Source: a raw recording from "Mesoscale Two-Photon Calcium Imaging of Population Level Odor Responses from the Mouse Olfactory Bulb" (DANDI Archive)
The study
Awake, head-fixed Thy1-GCaMP6f mice with a chronic cranial window, on a running wheel, received odours from an olfactometer while the glomerular layer of the dorsal olfactory bulbs was imaged by two-photon mesoscope. It asks how odours are represented across the glomerular population, during an odour and after it ends.

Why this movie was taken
It is an excerpt of one random-order session of a male mouse: eleven odorants (about 0.1% at the mouse) and mineral oil, 1 s every 20 s. Here: acetophenone 5.8-6.8 s, methyl salicylate 25.8-26.8 s, 1,4-cineole 45.8-46.8 s. Recorded wheel speed is 0.0 throughout. GCaMP6f brightens with calcium. Top: fluorescence. Bottom: dF/F against the mean before the first odour (dark grey none, white rise, black fall; -18% to +61%), smoothed, dim pixels damped. A single plane was imaged, 50-150 µm deep; three strips are stitched, black margins unscanned. Pixels 5 µm; 152 frames over 0-59.42 s, about 0.39 s apart, each averaging 6 raw frames. No motion or bleaching correction; the same baseline serves all three odours. Orientation may be rotated or mirrored. The excerpt was not chosen for its content.

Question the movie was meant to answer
Does fluorescence change around each odour pulse, and if so where, when, in which direction and for how long, and does this differ between odours?

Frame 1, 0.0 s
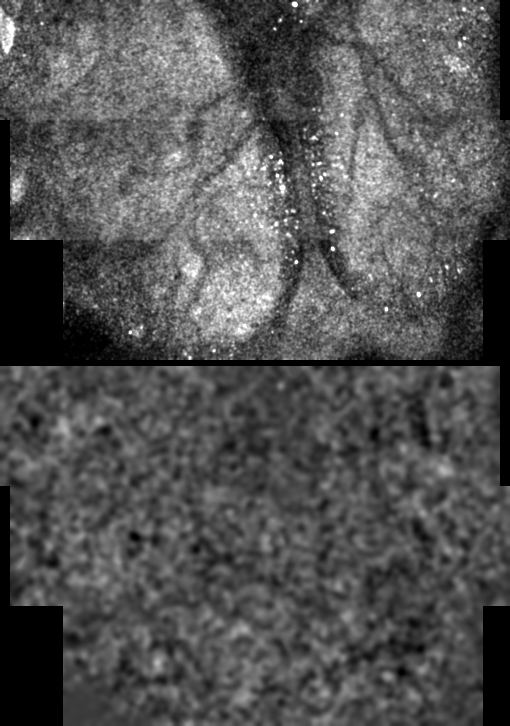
The two dorsal olfactory bulbs of an awake mouse lie on either side of the dark midline, crossed by surface vessels that show as dark branches because blood carries no GCaMP6f and absorbs light. In Thy1-GCaMP6f bulbs the indicator is mainly in mitral and tufted cells, so the diffuse glow over both bulbs probably comes largely from their dendrites, with a few brighter patches, at the lateral edge and toward one end of a bulb, that could be glomeruli with high resting signal. The small bright specks along the midline are of uncertain identity, perhaps autofluorescent cells or debris.

From other work, sensory axons carrying the same odorant receptor converge on one or a few glomeruli per bulb, where glutamate excites mitral and tufted tufts while periglomerular and short-axon cells restrain them. An odour should therefore recruit a particular set of glomeruli, and calcium may outlast the pulse or fall below baseline where inhibition dominates. Three odours will test this.

For now, 5.8 s before acetophenone, the network is at rest: dF/F is a fine grain of small rises and dips, mostly photon noise, with no glomerulus-sized spot clearly standing out. Breathing-locked activity may continue, but 0.39 s averaging would blur it.

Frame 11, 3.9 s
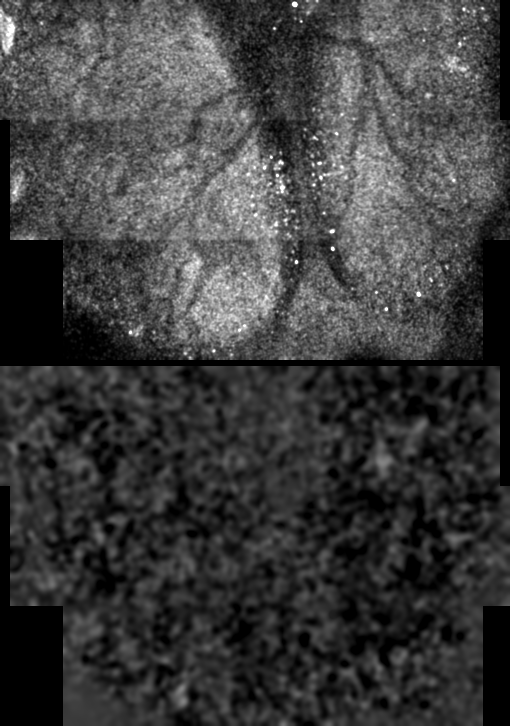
Without odour, the bulbs remain in their resting state, and no lasting set of glomeruli is recruited. Overall fluorescence wavers instead: dF/F in both bulbs shifts by a few percent between samples and is lowest at 3.9 s, about 5% below the pre-odour mean in one bulb and 7% below in the one with the sharper forked vessel. The dip is broad and the tissue between the bulbs falls by a similar fraction, so I would not read it as odour-like inhibition. Sniffs are known to produce small responses in all glomeruli at once (PMC3610170), but a change in overall brightness or a small movement in depth could do the same; the vessels do not shift sideways.

A few compact spots flash for a single sample. The strongest, in the forked-vessel bulb, brightened at 0.8 s and was gone by 1.2 s; another, near the end of the opposite bulb, appeared at 3.5 s and was gone by 3.9 s. These might be brief spontaneous transients in mitral and tufted tufts, though one sample each cannot prove it. Odour responses should therefore be judged by glomerulus-sized spots that persist or appear together across frames, not by bulb-wide shading.

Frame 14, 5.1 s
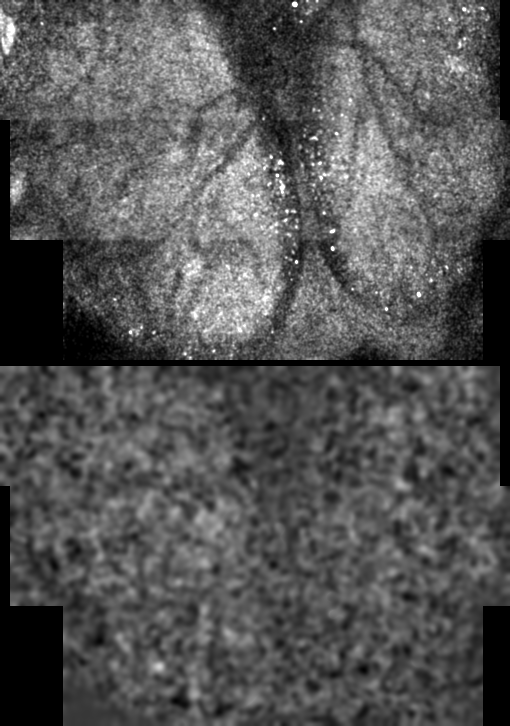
Both bulbs are still unstimulated, yet their mitral and tufted dendritic signal swings from mostly below the pre-odour mean at 3.9 and 4.3 s, through near-baseline at 4.7 s, to about 7-8% above it at 5.1 s. The rise is broad, slightly stronger in the bulb opposite the one with the sharper forked vessel, and picks out no discrete glomeruli. Because acetophenone is not due until 5.8 s, it cannot be an odour response.

Shared sniff-driven input, or a change in arousal or neuromodulatory tone, could lift activity this widely, but breathing and arousal were not shown here. The tissue between the bulbs brightens too, by about 4-6%, so part of the swing is probably common to the whole field rather than local activity. Thin streaks of apparent rise along the bright elongated patch in the opposite bulb could be slight displacement of a sharp edge, although the vessels there do not measurably shift.

A compact spot beside the midline, in the bulb with the forked vessel, brightens at 4.3 s and is gone by 4.7 s, again too brief and isolated to call a glomerular response. The coming pulse therefore starts from a wavering baseline.

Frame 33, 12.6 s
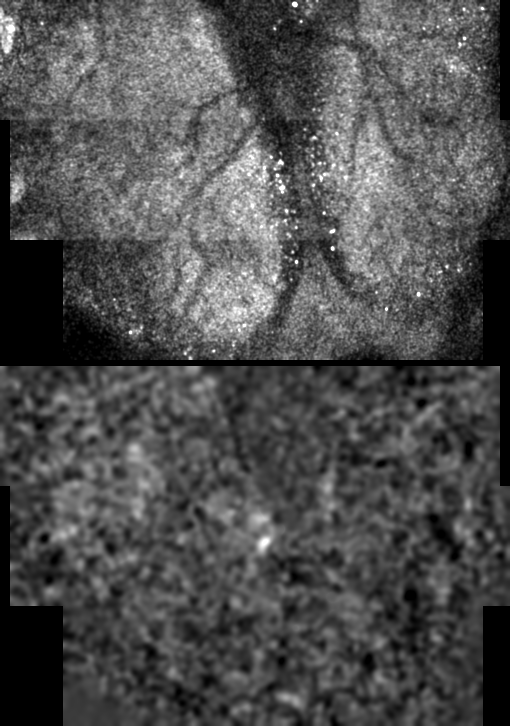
Acetophenone recruits a distinct set of glomerulus-sized sites in both bulbs. At 6.3 s, 0.5 s into the pulse, two sites in the bulb with the forked vessel, one near the midline and one farther lateral, are already about 60% and 45% above their surroundings. At 6.7 s both persist, the medial one now spreading along the medial side, and three sites on the opposite bulb's lateral edge reach about 90-140%. Appearing together within one sample of onset, as none did at rest, they fit receptor-specific sensory input exciting mitral and tufted tufts.

The sites then shut down at different speeds. Both forked-vessel sites and one lateral site fade by 7.5-7.9 s, about a second after offset. The other two lateral sites outlast the pulse: one declines to near baseline by 9.4 s, while its neighbour stays about 60-90% up until 8.7 s, is bright again at 9.8 s and then lingers weakly. Lingering odour or prolonged tuft depolarization could sustain them. Both bulbs dip slightly around 7.1 s, but no more than before the odour, so this is not evidence of inhibition.

Nearly 4 s after offset, a spot in the forked-vessel bulb brightens at 10.6-11.0 s in the place that flashed at 0.8 s, so it is probably a spontaneously active glomerulus. At 12.6 s a spot by the midline and a diffuse lateral rise appear in the opposite bulb, also too late to credit to the odour without repeats.

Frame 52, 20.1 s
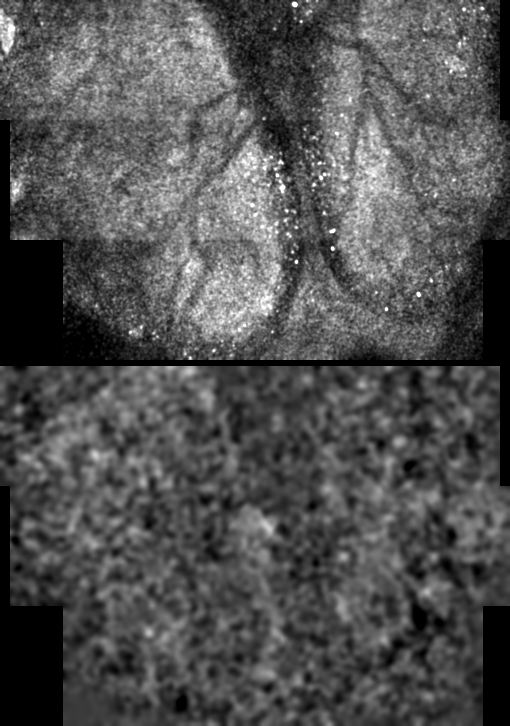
The bulbs have returned to a wavering resting state. The spot beside the midline at 12.6 s is gone by 13.8 s, when another appears near the end of the same bulb and vanishes by 14.2 s. In the forked-vessel bulb the spot that flashed at 0.8 and 10.6-11.0 s brightens once more at 13.4 s and fades at 13.8 s, which suggests one glomerulus whose mitral and tufted tufts burst spontaneously rather than sustained afteractivity. The long-lasting lateral acetophenone site shows at most faint traces.

In the bulb with the forked vessel, the lateral side dips at 13.8 and 17.7 s but recovers largely in between, so this is not steady post-odour inhibition. Its vessels keep their position while the shading changes, so sideways movement does not explain it; a small depth shift or reduced local drive remains possible.

At 20.1 s, a small patch in the opposite bulb brightens beside the midline, within about 80 µm of the 12.6 s spot. A spontaneously active glomerulus is possible, though a vessel borders this bright tissue. Methyl salicylate is still 5.7 s away.

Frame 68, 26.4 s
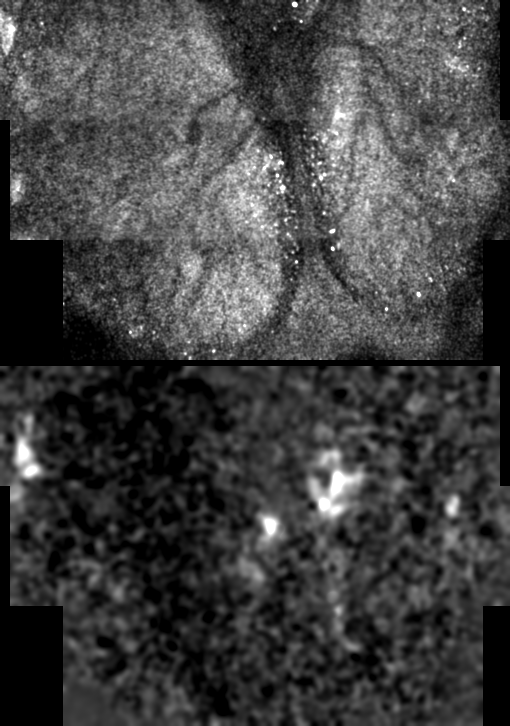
Methyl salicylate recruits both bulbs, at places different from the acetophenone sites. A cluster on the medial side of the forked-vessel bulb is already rising at 26.0 s and strong at 26.4 s, 0.6 s into the pulse, also in raw fluorescence. By then a small lateral site there, and a medial spot and a lateral-edge group in the opposite bulb, have also lit up, about 50-100% above their surroundings. This is what receptor-specific sensory input exciting mitral and tufted tufts would produce; the cluster probably spans several glomeruli. The medial spot lies within about 20 µm of the 20.1 s patch, making spontaneous glomerular activity there more plausible.

Most of the opposite bulb falls about 6-13% below baseline at the same moment, as do smaller parts of the forked-vessel bulb, while the responding sites rise. No vessel shifts sideways, the dip is patchy rather than field-wide, and odour-suppressed mitral/tufted glomeruli beside excited ones are known in awake mice (PMC11908152), so lateral inhibition is a good candidate. A slight depth shift is not excluded, and the streak below the cluster may be motion.

Earlier, at 20.9-21.2 s, a broad rise of up to about 20% appeared on the flank and end of the forked-vessel bulb and had largely gone by 22.0 s, too early to be odour-driven.

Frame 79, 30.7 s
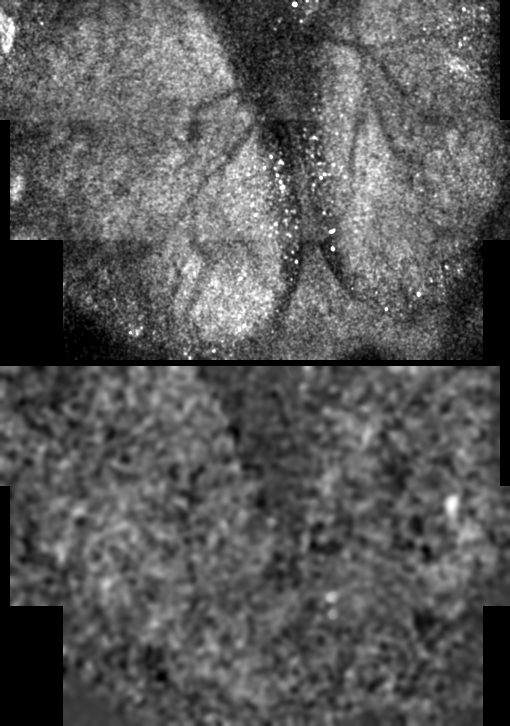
The methyl salicylate response splits into a brief majority and one long-lasting site. The medial cluster, the opposite bulb's medial spot and its lateral-edge group stay strong at 26.8 s, have weakened at 27.2 s, 0.4 s after offset, when the cluster is a faint ring, and are essentially gone by 27.9 s. Meanwhile the small lateral site in the forked-vessel bulb strengthens later, holds a peak of about 100-130% at 26.8-27.5 s, also in raw fluorescence, then steps down to about 80% by 28.7 s and is still about 50% up at 30.7 s, nearly 4 s after offset. Such staggered timing suggests glomerulus-specific dynamics: perhaps a high-affinity receptor population still sensing residual odour, or prolonged tuft depolarization, since GCaMP6f decay alone is probably too fast.

The opposite bulb's dip persists through 27.2 s and has lifted by 27.5 s, as the brief sites fade. Inhibition recruited by the active glomeruli and released with them would fit this timing, and the vessels hold their position throughout; one trial cannot prove it, and a small depth shift remains possible. The broad slight rise at 30.7 s resembles earlier baseline swings.

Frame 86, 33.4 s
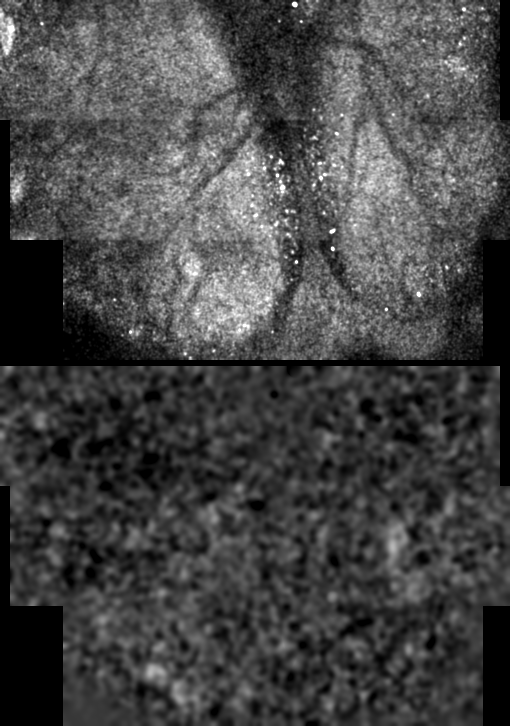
The long-lasting methyl salicylate site is finally shutting down. In the forked-vessel bulb, the small lateral site holds about half its peak at 30.7-31.1 s, weakens over 31.5-31.9 s (about 5 s after offset) and leaves only faint traces from 32.3 s on. A gradual fade suits mitral and tufted tufts losing residual drive.

Other sites switch on late and together. At 31.9 s patches brighten along the forked-vessel bulb's flank and toward its end, and a spot near the opposite bulb's end rises by about 70%; at 32.3 s a second spot joins it there while the flank fades, and by 33.4 s only traces remain. Starting 5 s after offset, this is probably spontaneous or sniff-driven activity of many mitral and tufted tufts, and it resembles the flank rise at 20.9-21.2 s, though a delayed odour effect remains possible.

Overall fluorescence swings up at 32.7 s and down by 33.1-33.4 s in both bulbs. The vessels keep their place and both bulbs move together, so a field-wide swing explains this better than inhibition.

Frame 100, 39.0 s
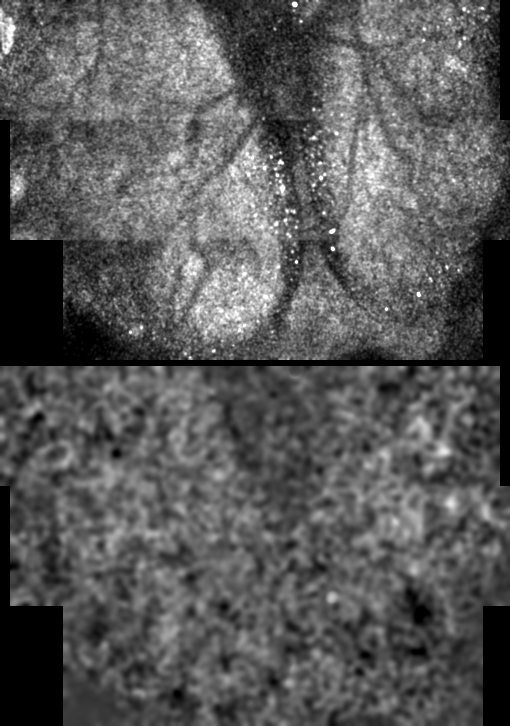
With methyl salicylate 6.6-12.2 s in the past and 1,4-cineole still 6.8 s away, the bulbs are back in ongoing activity, and several places reactivate. Near the end of the opposite bulb, around the pair seen at 32.3 s, a compact spot shows at 34.2 s, is absent at 35.4 s, returns at 36.2 s, is more spread at 37.0 s and gone by 39.0 s. Such recurrence strengthens the case for spontaneous bursts in mitral and tufted tufts, probably driven by sniffs or intrinsic excitability, although bright tissue borders it.

Beside the forked vessel, a compact pair brightens at 33.8 s and fades through 34.2 s; the vessel itself does not shift, so a local transient is as likely as displacement. The lateral methyl salicylate site flickers up again at 36.6, 38.2 and 39.0 s, about 30-45% above its surroundings, perhaps ongoing spontaneous drive to the same tufts rather than residual odour.

By 39.0 s both bulbs are raised by about 10% without a glomerular pattern, while a patch toward the end of the forked-vessel bulb has dipped. A shared sniff-linked or field-wide brightness change could explain the rise.

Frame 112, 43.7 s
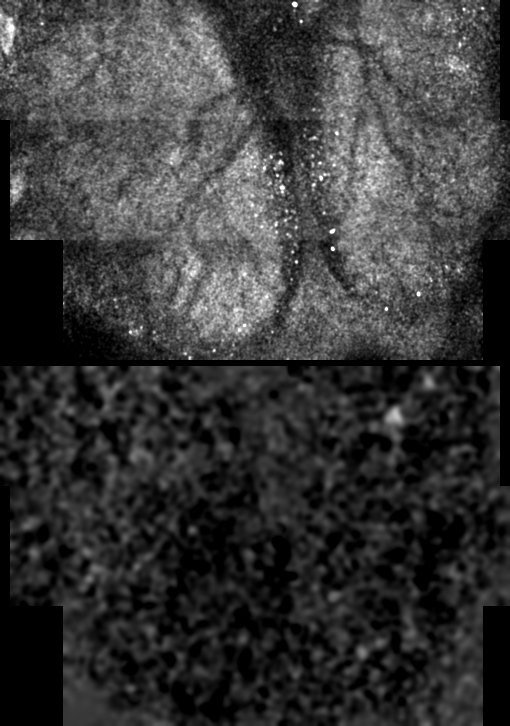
Without odour, the bulbs keep producing brief, scattered events rather than a stable pattern. In the forked-vessel bulb a compact pair shows at 39.7 s, the spot known from 0.8-13.4 s faintly at 41.7 s, a spot with a diffuse halo at 42.1 s, and another at 43.7 s; in the opposite bulb a spot near its end flares at 40.9 s. Each lasts about one sample. The 42.1 s spot lies where the pair brightened at 33.8 s, and the 40.9 s spot where one rose at 31.9 s, so at least some are probably glomeruli whose mitral and tufted tufts burst repeatedly. The 43.7 s spot is also credible as local activity because it brightens while its surroundings fall.

Overall fluorescence is up at 40.5-40.9 and 42.5 s, then drops by about 9% in both bulbs at 43.7 s. That dip precedes 1,4-cineole by 2.1 s, so it is not odour-evoked inhibition. The tissue between the bulbs falls by about as much and the vessels stay in place, which points to a field-wide change; reduced sniff-driven input could contribute.

One persistent midline dot coincides with a bright speck in raw fluorescence, so it is probably not a glomerulus.

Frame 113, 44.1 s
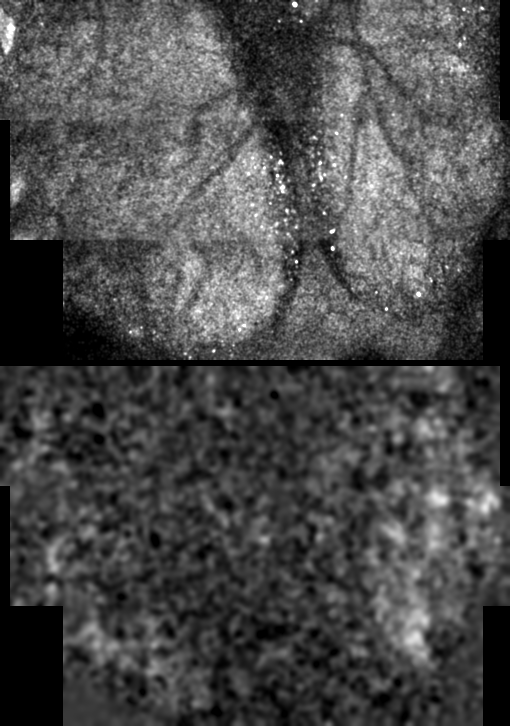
The bulbs swing from a shared dip to a one-sided rise within a single sample, 1.7 s before 1,4-cineole, so this cannot be an odour response. At 44.1 s the forked-vessel bulb brightens along its lateral half and toward its end, where a ragged band contains several brighter patches, while its medial tissue is only near baseline. The opposite bulb recovers to about baseline, with weak rises along its lateral edge and end.

The forked vessel stands out slightly darker against the brighter tissue but does not move. The band resembles the flank rises of 20.9-21.2 and 31.9 s, and its compact patches could be glomeruli whose mitral and tufted tufts were driven together by a strong sniff or an arousal change. The bulb's surface curves away laterally, so a small shift in depth would also change these flanks most; one sample cannot separate the two.

The 43.7 s spot is already gone, consistent with a brief event. Cineole will therefore arrive on an unstable baseline, especially in this bulb.

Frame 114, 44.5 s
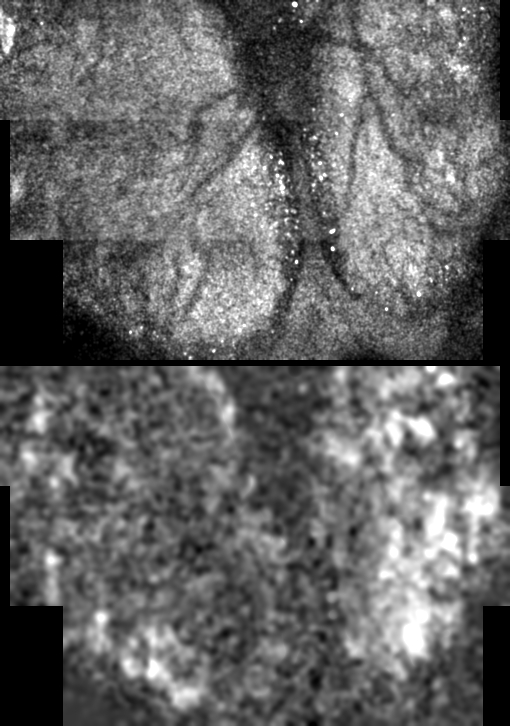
The bulbs' pre-cineole rise is building into a large shared event, still 1.3 s before the pulse and so not odour-evoked. In the forked-vessel bulb, now about 23% up on average, the lateral band and end patch from 44.1 s intensify, and new compact patches appear farther along the bulb, including one on its medial side. Raw fluorescence brightens too, with mottled, glomerulus-sized patches on the lateral flank. The opposite bulb rises about 12%, mainly along its end and lateral rim, with much of its centre closer to baseline.

Persistence over two samples rules out a single-sample glitch, and the separate patches suit many mitral and tufted tufts excited together, perhaps by a bout of strong sniffing or an arousal change; the still wheel does not exclude either. The pattern repeats that of 21.2 s, as recurrent activation of the same glomeruli would. The strongest changes hug both bulbs' curved flanks and a bright sliver lines the opposite bulb's medial edge, as a depth shift could produce, yet vessels stay in place and the midline specks do not dim or blur, so movement is a possible contributor rather than the likely main cause.

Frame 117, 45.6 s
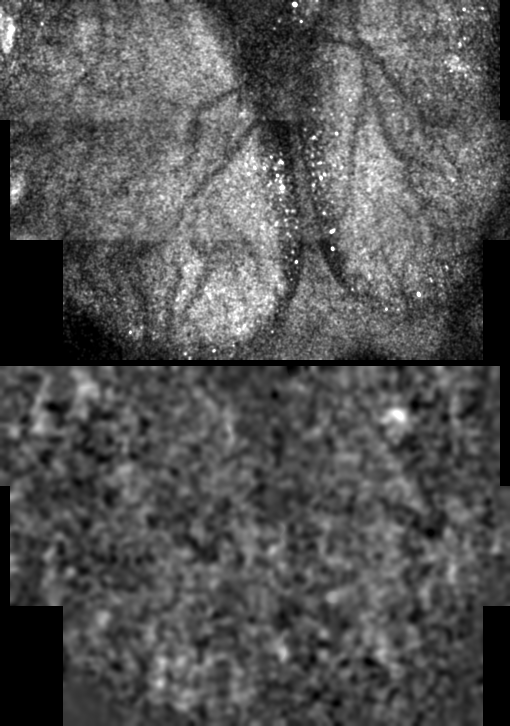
The large shared event ends just before 1,4-cineole, leaving both bulbs about 7% above their pre-odour mean. In the forked-vessel bulb the lateral patches stay strong at 44.9 s, break into a weaker, more diffuse glow at 45.3 s and are almost gone by 45.6 s. The opposite bulb's end patch fades on the same schedule. GCaMP6f could report a collapse of mitral and tufted drive this quickly, as after a burst of sniffing.

A sharp sliver on the opposite bulb's medial edge strengthens at 44.9 s, persists at 45.3 s and vanishes with the glow. It widens that bulb's bright outline by a few tens of micrometres, which fits either a rim glomerulus or a slightly different depth. The vessels do not move as the event ends, so sideways displacement is not the explanation.

One compact spot beside the forked vessel stands out at 45.6 s, in the same place as the brief 43.7 s spot. A locally reactivating glomerulus is therefore likely. The nominal pulse is still about 0.2 s away, so I would not credit it to cineole.

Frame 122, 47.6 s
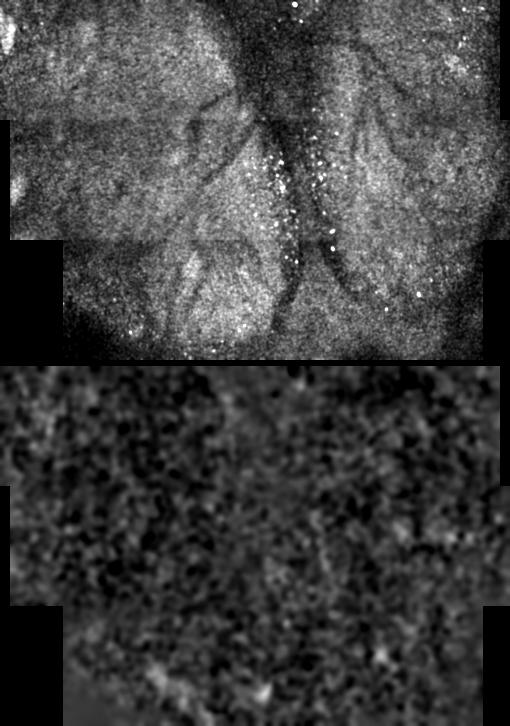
1,4-cineole drives the strongest single sites so far, and its pattern differs from those of acetophenone and methyl salicylate. At 46.4 s, 0.6 s into the pulse, two compact sites on the medial edge of the opposite bulb, toward its end, rise by about 200% and 100% and become obvious in raw fluorescence. A weaker site, up about 80%, lies farther along that edge, and a loose, faint medial group appears across the midline in the forked-vessel bulb. Receptor-specific input exciting mitral and tufted tufts best explains this, with the two medial groups perhaps matching glomeruli of both bulbs; the faint group lies among midline specks and is the least certain.

The strong pair persists at 46.8 s and then decays unequally: at 47.2 s the site nearer the end remains near 170% while its partner has fallen to about 60%, and at 47.6 s it is still about 50% up. Several forked-vessel sites, mainly lateral and toward the end, emerge at 47.2 s; some are already weakening at 47.6 s, perhaps slower-recruited glomeruli.

Both bulbs dip by about 4% at 47.6 s. This is no larger than dips seen without odour, so it is weak evidence for post-odour inhibition, though it may make the decay look faster.

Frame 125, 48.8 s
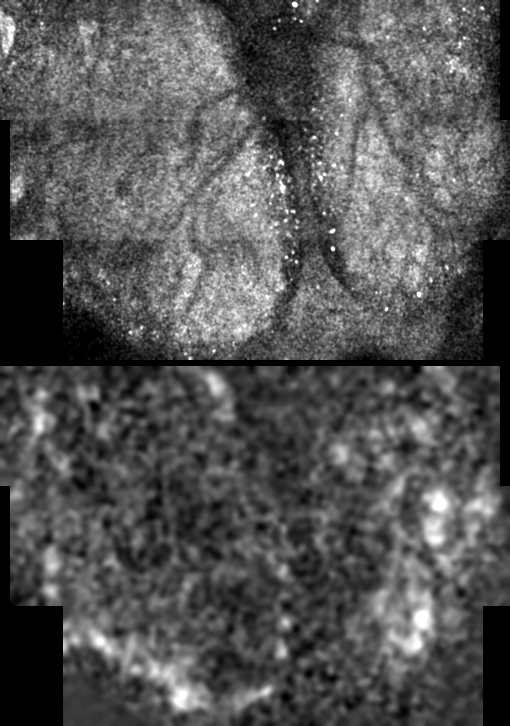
The cineole response fades, and the bulbs then enter another shared swing. In the opposite bulb, the longer-lived cineole site near the end of the medial edge stays about 50-70% above its surroundings at 48.0-48.4 s and still about 45% at 48.8 s, although the broad dip makes it look faint at 48.4 s. These mitral and tufted tufts therefore probably kept some drive for well over a second after offset.

At 48.4 s both bulbs fall, most deeply the forked-vessel bulb, by about 10%; one sample later its lateral flank and end brighten in several glomerulus-sized patches, also mottled in raw fluorescence, while the opposite bulb's end rim rises. This repeats the dip and flank rise before cineole, with nearly the same map of patches, so I would not call it a delayed odour response or rebound from inhibition. The vessels do not shift, which makes a recurrent sniff- or arousal-driven excitation of the same glomeruli more likely than simple displacement; a small depth shift at the curved flanks is not excluded.

